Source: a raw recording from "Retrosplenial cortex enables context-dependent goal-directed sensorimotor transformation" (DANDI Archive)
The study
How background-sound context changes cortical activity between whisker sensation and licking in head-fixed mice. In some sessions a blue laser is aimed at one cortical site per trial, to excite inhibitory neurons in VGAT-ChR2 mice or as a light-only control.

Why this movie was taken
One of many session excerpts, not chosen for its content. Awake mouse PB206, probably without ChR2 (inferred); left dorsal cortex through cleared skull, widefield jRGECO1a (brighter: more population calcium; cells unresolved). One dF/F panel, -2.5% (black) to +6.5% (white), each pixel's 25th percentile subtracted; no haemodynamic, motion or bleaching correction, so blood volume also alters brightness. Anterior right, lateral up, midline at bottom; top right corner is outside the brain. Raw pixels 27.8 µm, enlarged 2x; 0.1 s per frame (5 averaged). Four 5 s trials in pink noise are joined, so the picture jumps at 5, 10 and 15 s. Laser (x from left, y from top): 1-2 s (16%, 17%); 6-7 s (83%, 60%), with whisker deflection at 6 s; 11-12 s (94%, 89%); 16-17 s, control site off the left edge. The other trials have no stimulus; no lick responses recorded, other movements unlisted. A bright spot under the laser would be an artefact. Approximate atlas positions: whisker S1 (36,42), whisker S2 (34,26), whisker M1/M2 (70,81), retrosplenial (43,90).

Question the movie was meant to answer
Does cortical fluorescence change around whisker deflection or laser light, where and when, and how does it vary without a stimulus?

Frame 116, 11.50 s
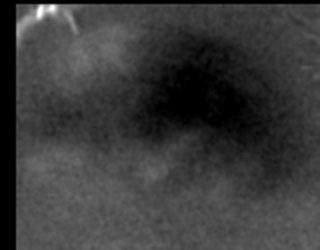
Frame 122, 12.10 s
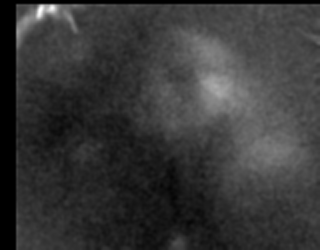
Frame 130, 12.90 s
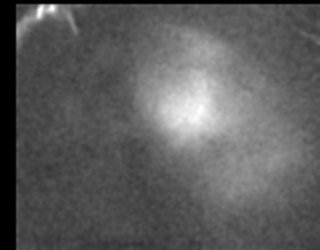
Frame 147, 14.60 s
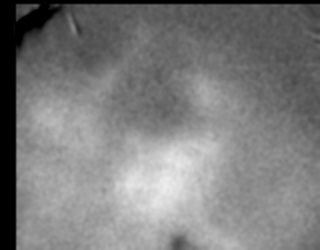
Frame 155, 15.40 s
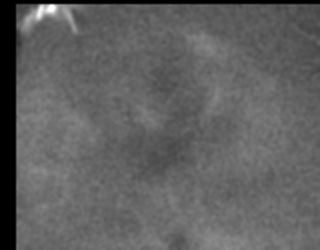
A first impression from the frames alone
Sensory and frontal foci move as mirror-paired map positions during spontaneous activity. Seen: a more posteromedial sensory focus accompanies a more medial frontal patch (12.5, 12.9, 13.6 s), while an anterolateral sensory focus accompanies a more lateral frontal patch (12.1, 13.0, 14.2 s). The 19.3 s burst repeats the medial pairing. The summary reports position correlations of 0.95 here and recurrence in other recordings. The mirror-like projection has been found with stimulation (PMC11469677, cited in the summary); here it appears without stimulation. Inference: reciprocal corticocortical topography organises ongoing activity, although shared movement-related thalamic drive would look the same.

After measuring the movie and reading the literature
Paired touch and motor spots shift together
In one awake mouse, a bright spot in the front, side part of the touch cortex and a fainter spot in the frontal motor cortex shift sideways within the same tenth of a second in all four trials, as expected if matching points of two known maps are active together; the cause is untested.

The cause of this pairing was not tested: there are no movement data or silencing here, and the 50 Hz recording was not used. What can be said is where and when the activity appears.

Between 12.0 and 14.4 s the brightest spot in anterior sensory cortex alternates between an anterolateral and a more posteromedial site about 1 mm apart, and a fainter frontal spot shifts by about 0.9 mm in the same 0.1 s frame. The lateral pairing holds in 13 of 13 frames, the medial pairing in 8 of 13; 12.5 and 12.9 s, named by the first reader, are poor examples. Free peaks give r=0.78, not 0.95; a contrast between boxes placed on the two states gives 0.94.

The co-shift occurs in all four trials here and in 19 of 20 trials of five other movies. A stricter test removes overall brightness and the glow in between. PB206 then passes in 7 of 8 trials, the other three mice in only 9 of 16. The claim is therefore narrowed to PB206.

Could processing have made it? The 25th-percentile subtraction is a constant per pixel and cannot move spots from frame to frame. Averaging five frames hides lags below 0.1 s and could blend a sequence into a pair. The excerpt was not chosen for content, but this window was picked because it looked paired. Projection of light from depth and scatter blurs foci; a simulated Gaussian halo is far too weak, yet tissue between the spots follows them (r=0.78). Blood-volume change is too slow for such hops (inference), and measured motion was at most 0.1 px.

'Mirror' is less secure. The PB206 map reverses along the sensory-frontal axis in 8 of 8 trials, opposite to simulated spread. In its second movie this beats all nine shuffles; in this movie it does not, and pooled maps in the other mice do not reverse. Switching between two states fits about as well as continuous movement.

The best reading is topographic co-activation of matching map points. Shared thalamic or movement drive is as likely as direct corticocortical coupling; edge flicker followed the contrast (0.53), and each window follows a laser.

Novelty is modest. The source computes pre-stimulus seed maps with orofacial seeds. The nearest opened paper, PMC11469677, shows the mirrored map with stimulation; PMC4909937 shows body-part-specific motor partners; PMC6608481 could not be opened. What remains new is single-trial hopping in one mouse.

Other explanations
1. Shared movement-related drive (thalamic input or reafference): untested, about 50% as the main driver. Zero lag at 0.1 s cannot separate it from corticocortical coupling.
2. Light spread or one continuous band: about 10% as the whole cause in PB206. Simulated Gaussian halos give frontal slopes of at most 0.014, against 0.32-0.43 in seven of eight PB206 trials and 0.21 in the eighth; heavier-tailed scatter was not modelled. It does contribute: lateral spots merge, and the simulated halo also reproduces the across-axis coefficient (simulated 1.1-1.3, seen 0.8-1.1). In other mice, where 7 of 16 trials fail after spread removal, it remains a serious rival.
3. Switching between states rather than continuous map movement: about 50%. Within-state correlations are 0.79 (lateral, 13 frames) and 0.44, p=0.13 (medial, 13 frames); frames are not independent, so continuous movement is not shown.
4. Blood volume or brain motion: under 5%; hops take a few tenths of a second and vessel shift is at most 0.1 px.
5. Laser after-effect: the window begins as a laser ends, so strictly spontaneous is not assured; the relation is the same in all four trials, all measured after a laser.

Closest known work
PMC11469677, opened, nearest paper opened: more lateral sensory stimulation gives a more anterior frontal centre, a mirror-reflected map at about half scale (functional r 0.25-0.92, slopes 0.30-0.66). Same: jRGECO1a widefield in awake mice, topographic sensory-frontal map. Differs: driven by light, in whisker S1/S2, not ongoing activity in more anterior cortex.
PMC4909937, opened: seed maps from head-fixed mice in spontaneous and reward periods show separate motor-cortex islands for hindlimb and barrel seeds. Same topographic partner idea; other body parts, time-averaged.
PMC5328594, opened: spontaneous motifs follow intracortical projections; barrel neurons tied to barrel and motor cortex.
PMC5648115, opened: awake delta-band calcium connectivity; no mirrored sensory-motor map in passages read.
PMC6608481 (Vanni and Murphy 2014), NOT openable: its title reports extensive reciprocal connections between somatomotor areas from spontaneous activity; probably the true nearest precedent.
Mohajerani 2013: seen only as a citation.
Left as new: the frame-by-frame hopping in single trials of one mouse.

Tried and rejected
Free peak pairing across whole clips: weak. Map-topography correlation: rejected as evidence on its own, since trial shuffles in this movie reach 0.87 against 0.91; coupling strength does discriminate (mean squared 0.12-0.31 against at most 0.06 shuffled). Mirror sign: not distinguished from shuffles in the main movie, and 3 of 4 single trials of the PB189 movie and 1 of 4 in one PB205 movie were negative although their pooled values were positive. Control contrasts elsewhere on cortex: r -0.30 to 0.14. A steady rhythm of the hops was not shown (spectral peaks 0.36-1.07 Hz in 2.8 s windows). A check returned nothing and was rerun as 31 and 32. Searches for spiral or travelling sensory-motor waves found no matching paper.

